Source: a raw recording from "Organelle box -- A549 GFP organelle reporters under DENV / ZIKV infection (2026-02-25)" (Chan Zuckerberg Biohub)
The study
Live A549 human lung adenocarcinoma cells, each well carrying one GFP-tagged organelle marker, were imaged in 3D every 6 h on a spinning-disk confocal in two uninfected wells, a dengue-infected well and a Zika-infected well.

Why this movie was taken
It is one of 9 fields of dengue-infected well C2 with this marker, in a collection that allows comparison with Zika (D2) and uninfected (A2, B2) wells; it was not chosen for what it shows. Left panel: GFP-tagged MAP1LC3B, a marker for autophagosomes, as a maximum projection that may not span the whole cell depth, gamma 0.7, fixed contrast; the brightest parts can saturate. Right panel: label-free phase of the same field, one plane. 0.352 µm per pixel. Four frames, at 0, 6, 12 and 18 h after the first; filming began a few hours after virus was added, dose not given. No channel reports which cells are infected. Cells can move, divide or detach unseen between frames. Bleaching, drift and focus are uncorrected. Fields of one well may overlap and are not independent replicates.

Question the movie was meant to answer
Do the distribution and brightness of GFP-MAP1LC3B, and the number and appearance of the cells, change over 18 h in a dengue-exposed well, and if so how?

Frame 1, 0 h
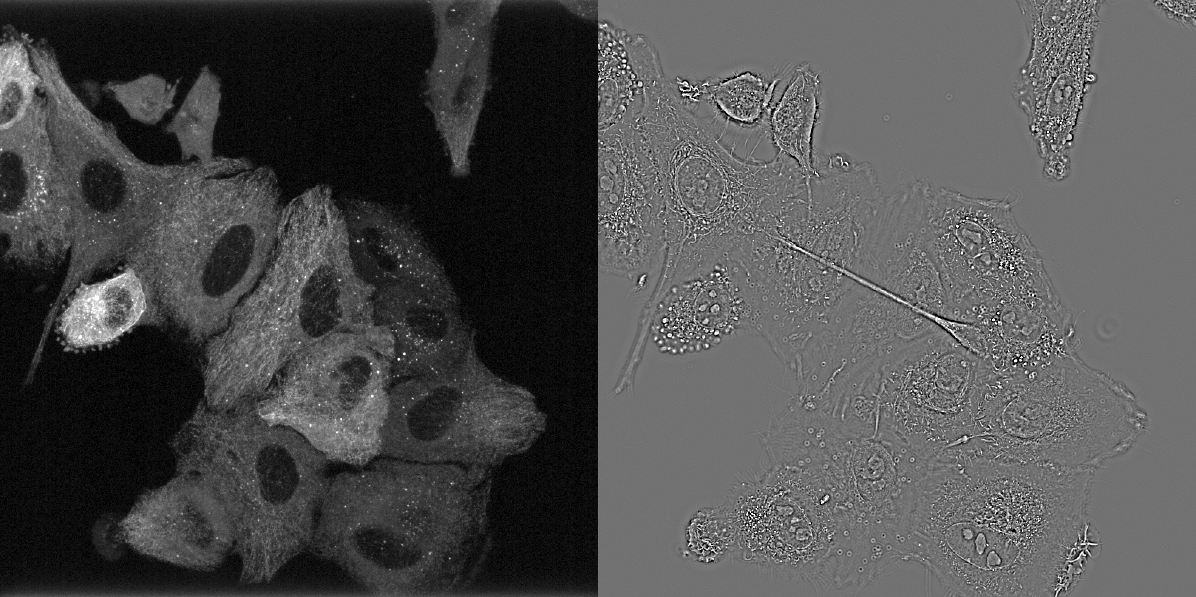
These A549 lung epithelial cells carry GFP-tagged LC3B, which normally cycles between a soluble cytosolic form and a lipid-linked form on autophagosome membranes. Fusion with lysosomes then degrades the cargo along with the LC3B trapped inside. A dot is therefore probably an autophagosome or autolysosome, and dot number reflects the balance of formation and clearance. Dengue virus replicates on remodelled ER, and in other cells it induces autophagy that consumes lipid droplets [PMC3185800]. The experiment asks whether these cells' LC3B and survival change as infection could progress.

A few hours after virus was added, most LC3B is probably in the unlipidated pool: spread cells show diffuse cytoplasmic signal around darker nuclei, with few puncta. The exceptions are one cell with a denser cluster beside its nucleus and two dim cells on the outer flank of the central group that are dotted throughout. Several cells show fine fibrous texture, probably LC3B along microtubules, which it is known to bind. Expression varies between cells.

Most cells are flat and attached, with clear nucleoli. One compact, very bright cell is fringed with small beads or blebs, and so are a second bright cell and the narrow cells standing apart. Uninfected wells of this experiment contain similarly beaded cells, so the beads do not indicate infection; the brightness may partly reflect thickness. Nothing here identifies infected cells, so this is an early reference, not an uninfected baseline.

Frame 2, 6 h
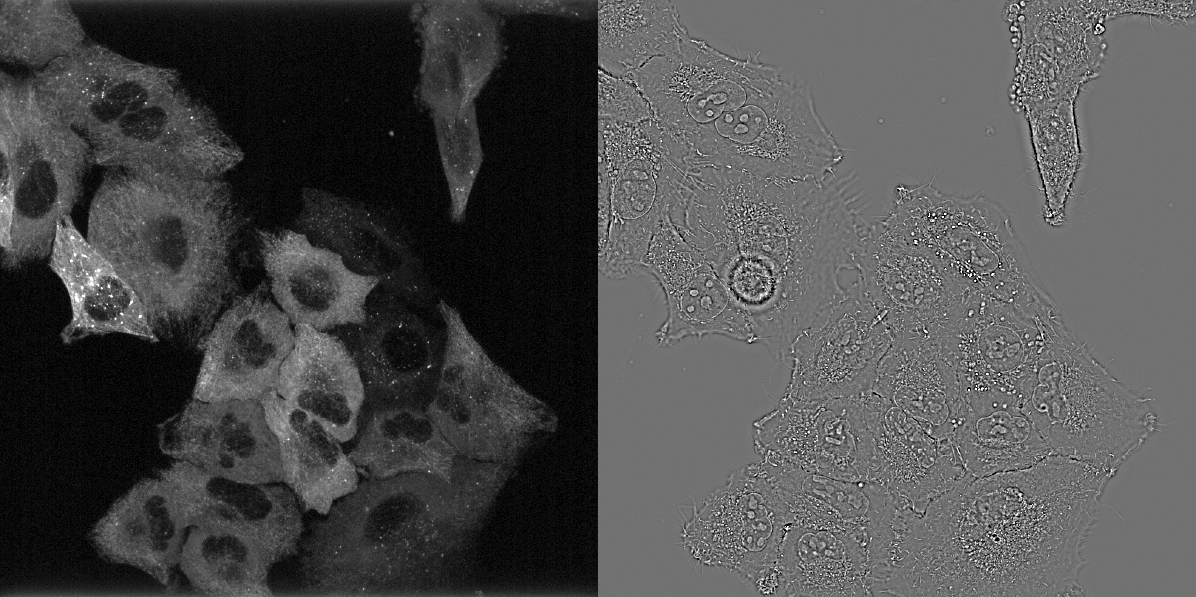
The population is probably still dividing rather than shutting down. The central group has gone from about eight nuclei to roughly a dozen, and several broad cells have given way to smaller neighbours. No mitosis was caught, so migration may contribute. Many nuclei are lobed, one into several separate-looking pieces, but uninfected wells hold such nuclei too, so the lobing shows neither recent division nor infection. In the upper group, two abutting nuclei share one spread cytoplasm with no visible boundary, each with its own organelle cluster on the far side. This is either a binucleate cell or two closely joined cells, possibly the two small compact cells seen nearby at 0 h, which are no longer recognisable.

LC3B remains mostly diffuse or fibrous, and puncta are if anything sparser, falling from about 11 to 8 per 1000 µm² of cell, so there is no population-wide shift to autophagosomes. The uninfected fields checked dip over the same interval. The exception is a very bright angular cell with many large puncta. By position and brightness it is probably the earlier beaded cell, now spread, so its compact form was more likely a reversible contraction than lasting damage. Its puncta could mean more autophagosome formation, slower lysosomal clearance, or aggregation of abundant GFP-LC3B; infection cannot be assigned.

A round body without matching LC3B signal lies over a neighbouring cell, possibly a dead or detached cell.

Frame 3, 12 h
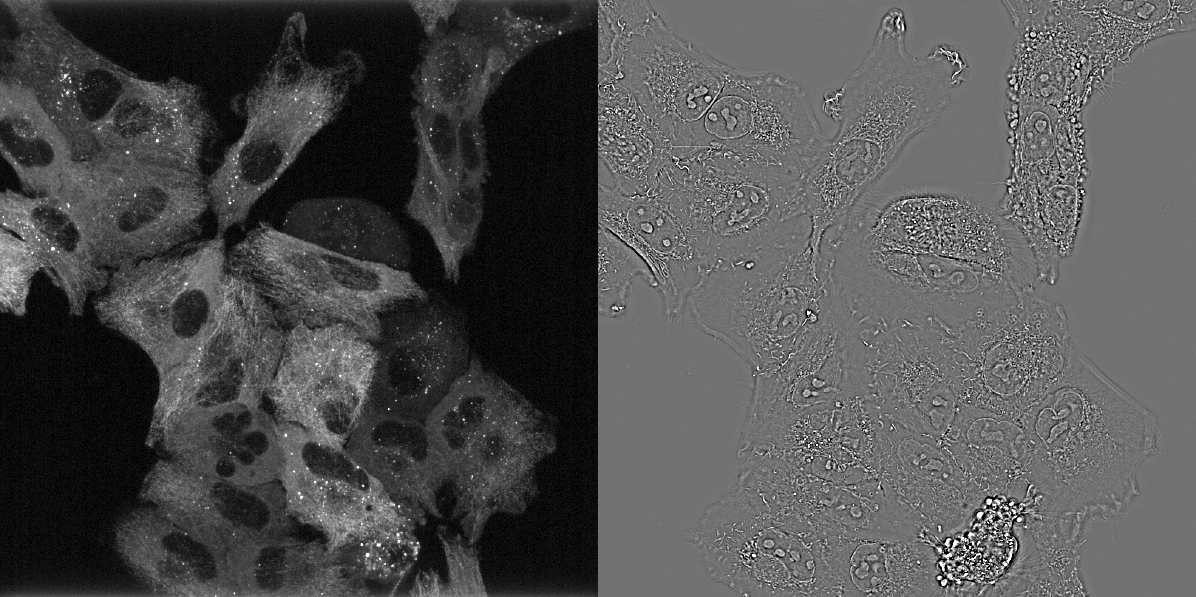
LC3B puncta are becoming more common, but unevenly. Their density has about doubled since 6 h, to roughly 16 per 1000 µm² of cell, or about 15 without the one blebbed cell. Several cells in the upper group and a newly arrived elongated cell now carry small puncta near their nuclei, while most LC3B stays diffuse or in a fibrous pattern, which has sharpened in several cells. More puncta could mean faster autophagosome formation or slower lysosomal clearance. Two of three uninfected fields also rose in this interval, though less, so growing density or time in culture may contribute as well as infection.

The cells still move and spread: the elongated one has ruffled protrusions and a thin tail. The two abutting nuclei of the upper group are now divided by a distinct border, so they probably belong to two cells rather than one binucleate cell. The highly punctate cell can no longer be followed, so its state may not have persisted.

At the lower margin, where a broad dim cell lay at 6 h, one cell is now shrunken, refractile and heavily blebbed, with coarse LC3B clusters. It may be that broad cell collapsed. It is probably dying, though thickness adds brightness and dengue cannot be assigned as the cause. A dim neighbour elsewhere has contracted into a granular dome of uncertain fate. The narrow cells apart from the group keep the beaded margins they had at 0 and 6 h, with no large vacuoles inside.

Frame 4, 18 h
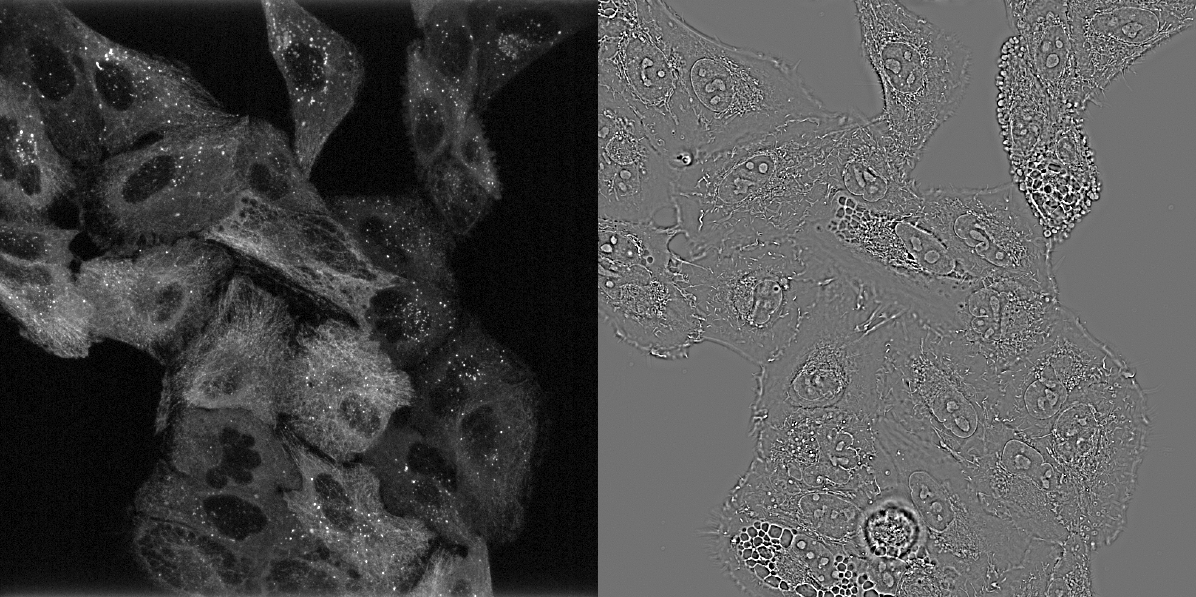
Several cells are now filling with large vacuoles, the clearest new change, while the monolayer stays mostly attached. A bright fibrous cell in the middle, one at the lower margin and one in the narrow right-hand strip contain packed, phase-distinct compartments, roughly 2–5 µm across where their walls are clearest. In the middle and lower cells these are dark holes in the LC3B signal without bright rims, so they are probably not enlarged autophagosomes; the strip cell's LC3B is netlike and harder to read. None of the three showed such compartments at 12 h, so the vacuoles formed within about six hours. Swollen endosomes, macropinosomes or dilated ER are candidates. Zika is known to cause vacuolation in other cells, including muscle precursors [PMC7508361], but dengue cannot be assigned here. The beads along the strip cells' margins are older and also occur on uninfected cells, so they are probably a separate feature.

LC3B puncta have become denser again, about 22 per 1000 µm² of cell, often near nuclei, while the typical diffuse signal has dimmed by about a fifth. Dimmer cytoplasm makes faint puncta easier to see, but the brightest puncta also rose, more modestly. Formation and slowed clearance remain inseparable.

The blebbed cell with coarse LC3B clusters is gone from its place; a round refractile body nearby, without matching LC3B signal, may be its remnant. The dim dome has probably respread, arguing against its death. Most nuclei and cell borders remain intact, so widespread killing is not evident by 18 h.

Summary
LC3B moves between a soluble pool and autophagosome membranes, and lysosomes degrade part of it, so dots reflect both formation and clearance. Over 18 h these A549 cells kept most LC3B diffuse or fibrous, while puncta dipped and then rose unevenly. At 0 h most cells had few puncta. By 6 h puncta were slightly sparser and smaller cells crowded the central group, suggesting division, though no mitosis was caught and migration may contribute; one very bright cell was strongly punctate. At 12 h puncta density had about doubled from 6 h, and one cell at the lower margin was shrunken and blebbed with coarse LC3B clusters, probably dying. By 18 h puncta were denser still, three cells contained packed vacuoles absent six hours earlier, and the blebbed cell had gone from its place. Most cells remained attached, with intact nuclei. Dengue is known to remodel ER and induce autophagy in other cells [PMC3185800], but no signal here shows which cells were infected.

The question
Partly. LC3B distribution changed: puncta went from about 11 per 1000 µm² of cell at 0 h to 8, 16 and 22 at 6, 12 and 18 h, concentrated in some cells. Typical brightness varied little to 12 h and was about a fifth lower at 18 h; changing cell make-up, expression, thickness and bleaching are not separated, and uninfected fields drifted either way. Three uninfected fields in two wells ended at about 11–14 puncta per 1000 µm², no higher than they began, whereas a second dengue field reached 19 and a Zika field 22. That fits a virus-associated rise, but dimmer cytoplasm makes puncta easier to count, and few fields from single infected wells cannot establish it. Cell cover grew from about 59 to 71% of the field, less than in the uninfected fields (to 87–98%), although starting density and movement across borders differ. One probable death (12 h) and three vacuolated cells (18 h) were the main changes in appearance.

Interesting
1. Vacuoles crowd three cells at 18 h, as LC3B-poor holes in at least two. They could be swollen endosomes, macropinosomes or dilated ER. The vacuolation is certain, its origin unknown. At 18 h a second dengue field has a similar cell and three uninfected fields show none as clear, which is suggestive but rests on few cells. The strip cells' marginal beads were present from 0 h and occur on uninfected cells, so they are probably unrelated. Dextran uptake, RAB7 and ER markers, with viral NS3 staining, would test this.

2. Fibrous LC3B looks weaker in the central group at 6 h and sharper at 12–18 h. LC3B binding to microtubules may increase as cells spread; focus and changing cell identity are alternatives, so I am moderately unsure. Uninfected cells show the same fibres, so the pattern itself does not need infection. Tubulin co-imaging, brief nocodazole and a lipidation-deficient LC3B G120A would help.

3. One central cell keeps a many-lobed nucleus from 6 to 18 h, in nearly the same place. This could reflect faulty mitosis or a persistent nuclear abnormality. The shape is clear, the cause uncertain. Similar nuclei occur in uninfected wells, so it is probably a trait of this line rather than of infection. Frequent imaging with histone and lamin markers would test it.

